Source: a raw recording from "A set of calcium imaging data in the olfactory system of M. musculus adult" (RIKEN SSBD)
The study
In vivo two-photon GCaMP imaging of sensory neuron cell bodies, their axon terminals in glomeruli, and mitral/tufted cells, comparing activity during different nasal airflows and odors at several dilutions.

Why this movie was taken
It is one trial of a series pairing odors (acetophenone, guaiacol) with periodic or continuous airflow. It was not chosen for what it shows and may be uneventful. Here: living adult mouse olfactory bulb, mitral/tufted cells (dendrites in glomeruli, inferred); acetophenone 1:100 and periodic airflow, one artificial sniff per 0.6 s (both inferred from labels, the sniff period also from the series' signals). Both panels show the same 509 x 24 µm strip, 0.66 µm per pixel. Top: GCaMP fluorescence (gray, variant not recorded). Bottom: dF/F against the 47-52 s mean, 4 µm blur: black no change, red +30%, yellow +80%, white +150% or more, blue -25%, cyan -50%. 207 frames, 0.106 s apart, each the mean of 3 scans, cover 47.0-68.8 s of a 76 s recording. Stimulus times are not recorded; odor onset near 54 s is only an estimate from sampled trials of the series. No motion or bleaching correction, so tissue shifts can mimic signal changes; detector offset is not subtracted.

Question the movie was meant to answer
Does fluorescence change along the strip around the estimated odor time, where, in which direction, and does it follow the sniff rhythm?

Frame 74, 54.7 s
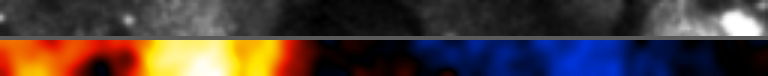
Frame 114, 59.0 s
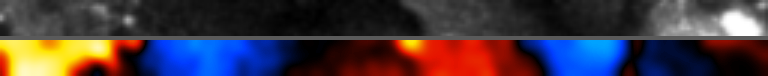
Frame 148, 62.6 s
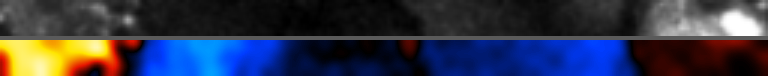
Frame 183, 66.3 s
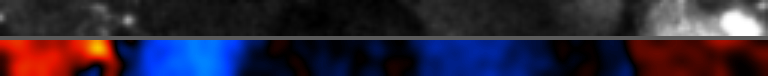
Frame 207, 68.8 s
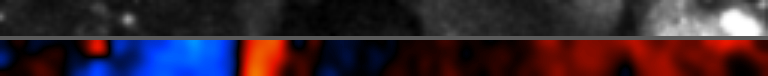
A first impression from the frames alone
A narrow band recruits itself late, with bursts growing sniff by sniff while the main odor response wanes. Seen: the band surges with its neighbour at onset and is then suppressed. From about 63.5 s it bursts every 0.6 s with rising amplitude, to about 130% at 68.4 s by the earlier notes, with sharp edges and raw brightening. The tissue beyond the punctum declines over the same period, and the directly adjoining dendrites stay about 30% low. The earlier notes report the same in the repeat trial. Inference: high-affinity receptors may be silenced at high concentration (adaptation or depolarization block) and recover as residual odor falls, so the band would report low concentration. Release from inhibition or rebound are alternatives. The growth has not ended when the clip stops.

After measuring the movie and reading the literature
Silenced patch reawakens after a strong odor
In both trials with a strong odor, a 25-micrometre-wide patch of one mouse's smell centre fired for about a second, fell silent, and then, two to three seconds after the main odor response ended, began pulsing with the sniffs and grew stronger over several seconds while a neighboring response faded; why it does so is untested.

What is untested comes first. Only mitral/tufted dendrites were imaged, in one strip. No axon signal, weaker acetophenone, blank or drug trial was available, and guaiacol came only at 1:1000, so odor and dose are confounded.

What is seen holds in 2 of 2 strong acetophenone trials. When odor arrives near 54.6 s, a band about 25 µm wide and its left neighbor surge for about a second without following the sniffs, then collapse below baseline. At 61-63 s the band sits at 42-44% of its linearized baseline. Sniff modulation falls to 12% in this trial; in the repeat it is 49%, because bursts had already restarted. Tissue to the right keeps its rhythm.

Two to three seconds after the main response ends (near 60.7 s), the band begins to burst once per sniff. Decoded peaks climb from 0.12 to 1.11 here and reach 1.22 in the repeat, against baseline maxima near 0.1, while far-left tissue declines. Growth is a trend with small reversals. The peak is nearer 110% than 130%, and the neighbor does not stay low: it begins to recover after about 66 s in both trials. Frame averaging gives a constant burst only 0.82-0.94 variation, and excerpting, motion and saturation do not explain the growth.

My best reading, at about 50%, is that strong odor silenced the band's sensory input and the input is recovering. The collapse after a strong surge, the loss of airflow rhythm and the neighbor's later recovery fit. Work in which mitral/tufted suppression nearly always mirrors reduced glutamate supports silent input. Inhibition within the bulb is a real rival at about 30%. Far-left activity alone is an unlikely source: in 4 of 4 guaiacol movies it is similar or stronger, yet the band keeps responding.

The stronger claim, that the band prefers weak odor and reports its fading, is weaker. Burst phase does move later by about 30 degrees in both trials, but the mid region moves earlier by 16 degrees and far-left hardly shifts. The band did not lead at onset. The strong negative correlation with far-left joins two trends. Elapsed time alone could drive recovery.

The nearest paper opened reports sensitive mitral/tufted glomeruli losing output at high concentration, attributed to inhibition rather than rapid adaptation. What remains new is the growing sniff-locked return after odor offset, in one band and two trials. The likely source paper could not be opened and may plot these traces. The deciding test is weak acetophenone from the start, with axon imaging of the same band.

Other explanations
1. Slowly released inhibition within the bulb (about 30%). For: inhibition can make glomeruli with sensitive input lose output at high concentration (PMC11908152), and band growth coincides with far-left decline in 2 of 2. Against: in 4 of 4 guaiacol movies far-left activity is similar to or above that in acetophenone (per-sniff means 1.3-1.9 with periodic air and 2.2-3.0 with continuous air during sniffs 3-10, versus 1.2-1.5), yet the band stays at +0.2 to +0.7 instead of -0.2 to -0.5. Also, far-left is already high while the band is still firing at onset. Inhibition from other, acetophenone-specific sources is not excluded.

2. Recovery from adaptation by elapsed time alone. Not separable from falling concentration here; shares the 50% above.

3. Post-inhibitory rebound or OFF response (about 10%). Against: growth starts 2-3 s after offset and is still rising at 8 s. The guaiacol movies do not test this fully, because the band was never suppressed there.

4. Depolarization block of the mitral/tufted dendrites themselves (about 5%). Against: fluorescence is below baseline in silence; block should keep calcium raised (inference).

5. Motion, focus, bleaching, sampling or display (under 2%): see tried_and_rejected.

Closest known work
Nearest opened: PMC11908152 (opened by passages). Same: mitral/tufted glomeruli, acetophenone among the odors, sensitive glomeruli losing output at high concentration. Differs: explained by inhibition, stated not to be rapid adaptation, whereas here there is a fast collapse after a strong first surge; no growing post-odor bursts in the passages read.

PMC6666444 (Lecoq 2009, Peripheral adaptation codes for high odor concentration in glomeruli): not openable. Known only through PMC4585128 and PMC4672005, which say fast adaptation at high concentration is peripheral and lower concentrations are mainly unaltered. Probably the nearest in mechanism; whether it shows bursts on washout is unknown.

PMC4585128 (opened): glomerular habituation after 30 s odor is peripheral. Differs: recovery over minutes.

PMC8059884 (opened): mitral/tufted suppression nearly always mirrors reduced glutamate, supporting silent input. Differs: no washout growth in the passages read.

PMC6397952 (opened): concentration-change cells. Differs: single-sniff steps, mostly increments.

PMC4672005 (opened): concentration and adaptation reshape mitral/tufted timing. Differs: no late recruitment in the passages read.

Left as new: the growing, sniff-locked return after odor offset, with a neighbor following later, in 2 trials.

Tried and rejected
Averaging and frame rate: a constant burst sampled as 0.106 s means gives peaks varying only 0.82-0.94 in a three-sniff cycle. That may add to the small reversals but cannot make the growth. Excerpting: the clip ends at 68.8 s of 76 s, so it hides the end of growth but cannot create it. Baseline choice: scaling only, and raw brightening is visible. Motion, duplicates, saturation: shifts up to 0.2 px, no duplicates, no saturation in the band. Depth rows of the band grow equally. Leakage into the neighbor: band and far-left explain only 21-35% of its late signal. Onset latency as an affinity test: differences at or below half a frame, and no support; the script also failed on movies 61-62. Growth just inside the gap (x 290-320) tracks the band and may be blur or an overlapping edge.

